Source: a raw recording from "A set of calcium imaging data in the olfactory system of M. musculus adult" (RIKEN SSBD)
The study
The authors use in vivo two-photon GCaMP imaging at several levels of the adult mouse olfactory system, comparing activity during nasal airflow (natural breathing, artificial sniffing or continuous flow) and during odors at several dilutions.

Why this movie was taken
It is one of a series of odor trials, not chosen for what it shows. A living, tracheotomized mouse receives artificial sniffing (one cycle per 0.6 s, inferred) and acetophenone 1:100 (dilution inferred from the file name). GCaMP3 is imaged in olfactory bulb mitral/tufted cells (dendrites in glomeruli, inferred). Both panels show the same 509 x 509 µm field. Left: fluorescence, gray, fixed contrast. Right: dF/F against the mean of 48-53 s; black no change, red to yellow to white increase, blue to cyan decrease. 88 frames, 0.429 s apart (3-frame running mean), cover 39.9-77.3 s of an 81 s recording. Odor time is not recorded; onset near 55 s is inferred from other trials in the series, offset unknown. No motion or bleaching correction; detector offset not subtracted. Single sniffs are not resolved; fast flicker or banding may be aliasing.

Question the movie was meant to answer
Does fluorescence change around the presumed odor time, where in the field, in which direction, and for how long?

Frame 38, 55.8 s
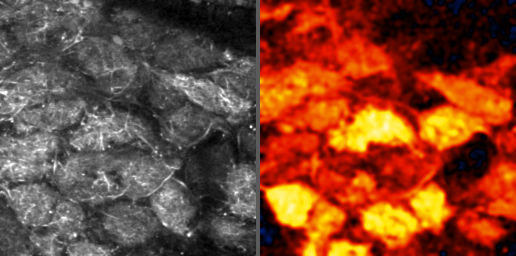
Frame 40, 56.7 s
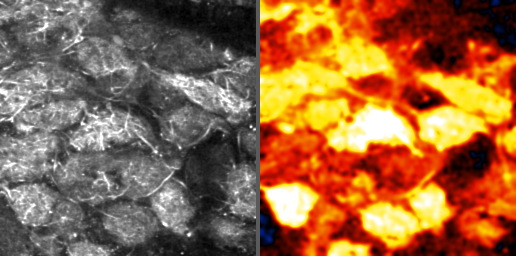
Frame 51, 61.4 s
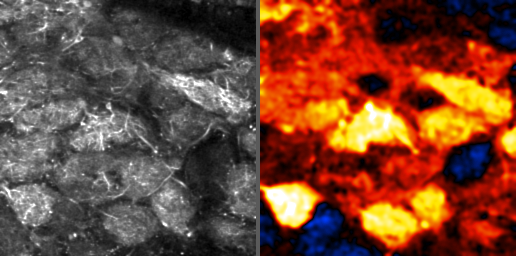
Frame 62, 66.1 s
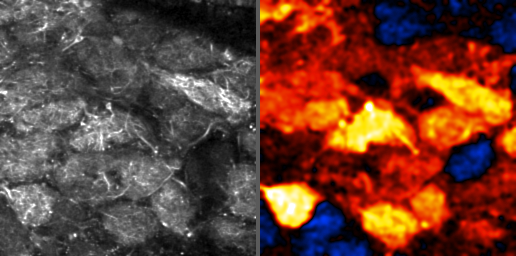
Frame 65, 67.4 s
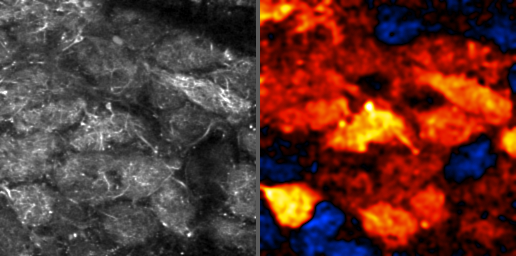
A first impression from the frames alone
A strong late responder was the glomerulus held at or just below reference during the odor. Seen: from about 56.7 to 66.6 s this outline is a gap at or slightly below reference among strongly active neighbours. The same outline fills with calcium at 68.7 s, strengthens to 70.0 s and stays raised to 77.3 s. The notes describe the late rise but do not link it to the earlier gap. Inference: out-of-focus light from active neighbours should add signal, so the real odor-time decrease may be deeper than displayed. Suppression followed by a rise at offset fits release from inhibition or rebound better than weak late odor drive. Delayed sensory input is not excluded.

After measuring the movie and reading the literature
Unexcited glomerulus during odor fires when odor ends
In three repeated trials of one field, a single olfactory-bulb glomerulus that stays near baseline for most of the presumed acetophenone period brightens by about half when its neighbours switch off, but the recording does not show that it was inhibited first.

The tests that would decide the mechanism, namely sensory-axon or glutamate imaging, a dilution series and GABA-receptor block, cannot be run on these files. The test that could be run, whether the glomerulus falls below its reference during odor, came out against the claim.

Glomeruli are the bulb's input modules; the calcium signal is thought to come from mitral and tufted cell dendrites. While acetophenone is presumably on, from about 55 to 67 s, most of the field brightens. One small round glomerulus stays dark in the dF/F map, then lights up when its neighbours switch off.

Both halves belong to one structure. The gap pixels all fall inside the late-active core, the image moves at most 0.05 pixel within a movie, and the sequence repeats in 3 of 3 trials of this field. Late dF/F peaks at 0.51-0.55 near 70-72 s, with 0.27-0.37 left at 75-77 s. Half-height comes at 68.3-68.6 s, after neighbours have fallen, so it is not their spilled light. The three-frame running mean blurs timing but cannot create such a rise.

Suppression is not confirmed. After an early bump of 0.10-0.18, the core sits at +0.01, +0.04 and +0.02, and only 1 of 54 frames from 59 to 66.6 s is below zero. It looks like a hole because its surroundings are bright. Real decreases are detectable: six other regions fall. Out-of-focus light could hide a decrease, but corrected values run from +0.04 to -0.09 with the background and weight chosen.

The wider field gives mixed evidence. None of six late-active regions was below reference during odor, and across weakly driven points odor and late levels correlate positively, opposite to a rebound rule. Yet one of six below-reference regions, a small spot at (115,83), does rise to 0.13-0.20 at offset, as release from inhibition predicts, and two others drift slightly positive later.

Inhibition balancing weak excitation remains my leading inference at somewhat under even odds. Rivals are input silenced at high concentration and driven as vapour clears, and sensory neurons that rebound themselves; a glutamate study finds most mitral/tufted suppression already in the input.

The phenomenon is known. A 2026 study of glomerular mitral/tufted dendrites, including acetophenone, reports OFF-active glomeruli suppressed during odor and proposes release from inhibition; OFF responses in mitral cells were noted earlier. The source paper could not be read. What remains is one repeatable example in one field, cause undecided.

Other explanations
(1) Falling-concentration drive, about 28%: at 1:100 the input or output is silenced (antagonism, depolarisation block, presynaptic or feed-forward inhibition) and is driven as residual vapour falls. For: early bump then silence; peak 2-4 s after neighbours fall and 0.27-0.37 left at 75-77 s. Against: half-rise within about 1.2 s of neighbours' fall. Needs a dilution series or glutamate imaging; none available. 
(2) Odor-inhibited sensory neurons that rebound, inherited by M/T cells, about 15%. PMC8059884 (opened) finds M/T calcium suppression nearly always mirrored in glutamate, so local inhibition cannot be preferred on calcium alone. 
(3) Plain delayed sensory input, about 9%: unlikely, over 12 s of delay yet timed to offset. 
(4) Artefact, about 3%. Motion at most 0.05 px; the 3-frame mean blurs timing by about one frame but cannot create a 0.5 rise lasting 9 s; dF/F against 48-53 s is not distorted by baseline drift (pre-odor means within 0.02); excerpting ends at 77.3 s, so duration is a lower bound. Visual contrast among bright neighbours does explain the impression of a suppressed hole.

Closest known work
PMC13066794 (opened by passages), nearest: two-photon imaging of M/T dendrites in glomeruli of Thy1-GCaMP6f mice, 5 s odors including acetophenone; OFF-responding glomeruli are suppressed during odor, and release from odor-evoked inhibition is proposed. Same: structure, odor, OFF response, proposed mechanism. Differs: population analysis; here GCaMP3, tracheotomized mouse, artificial sniffing, about 12 s odor (inferred), one OFF glomerulus without measurable suppression. Left as new: at most that single example. 
PMC4219419 (opened by passages): occasional OFF responses in mitral cells, none in almost 1000 external tufted cell-odor pairs. 
PMC8059884 (opened by passages): M/T calcium suppression mirrored by glutamate suppression. 
PMC11908152 (opened by passages): suppressed and non-monotonic M/T glomeruli; no OFF response in passages read. 
PMC6397952 (opened by passages): M/T cells selective for concentration decrements. 
PMC3578271 (abstract only): juxtaglomerular neurons code odor offset.

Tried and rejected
Motion as cause (at most 0.05 px). Gap and late patch being different structures (rejected). A decrease below reference in raw signal (not found, 1 of 54 frames; same test finds six regions that fall). Depth of suppression predicting OFF size (no). Pixel anticorrelation inside the glomerulus (-0.76 to -0.86) not used, because edge spill-over would produce it. Neuropil subtraction with three backgrounds: sign depends on background. My first reading that no suppressed region rebounds was too strong: (115,83) does rise, with a plateau rather than a pure fall-off from the adjoining oval in trials 7 and 8, so spill-over does not fully explain it; a dim top-right corner patch ends +0.06 to +0.12 and (210,160) ends +0.02 to +0.06 at 75-77 s. Sensory input, lower dilutions and receptor block: cannot be tested here.

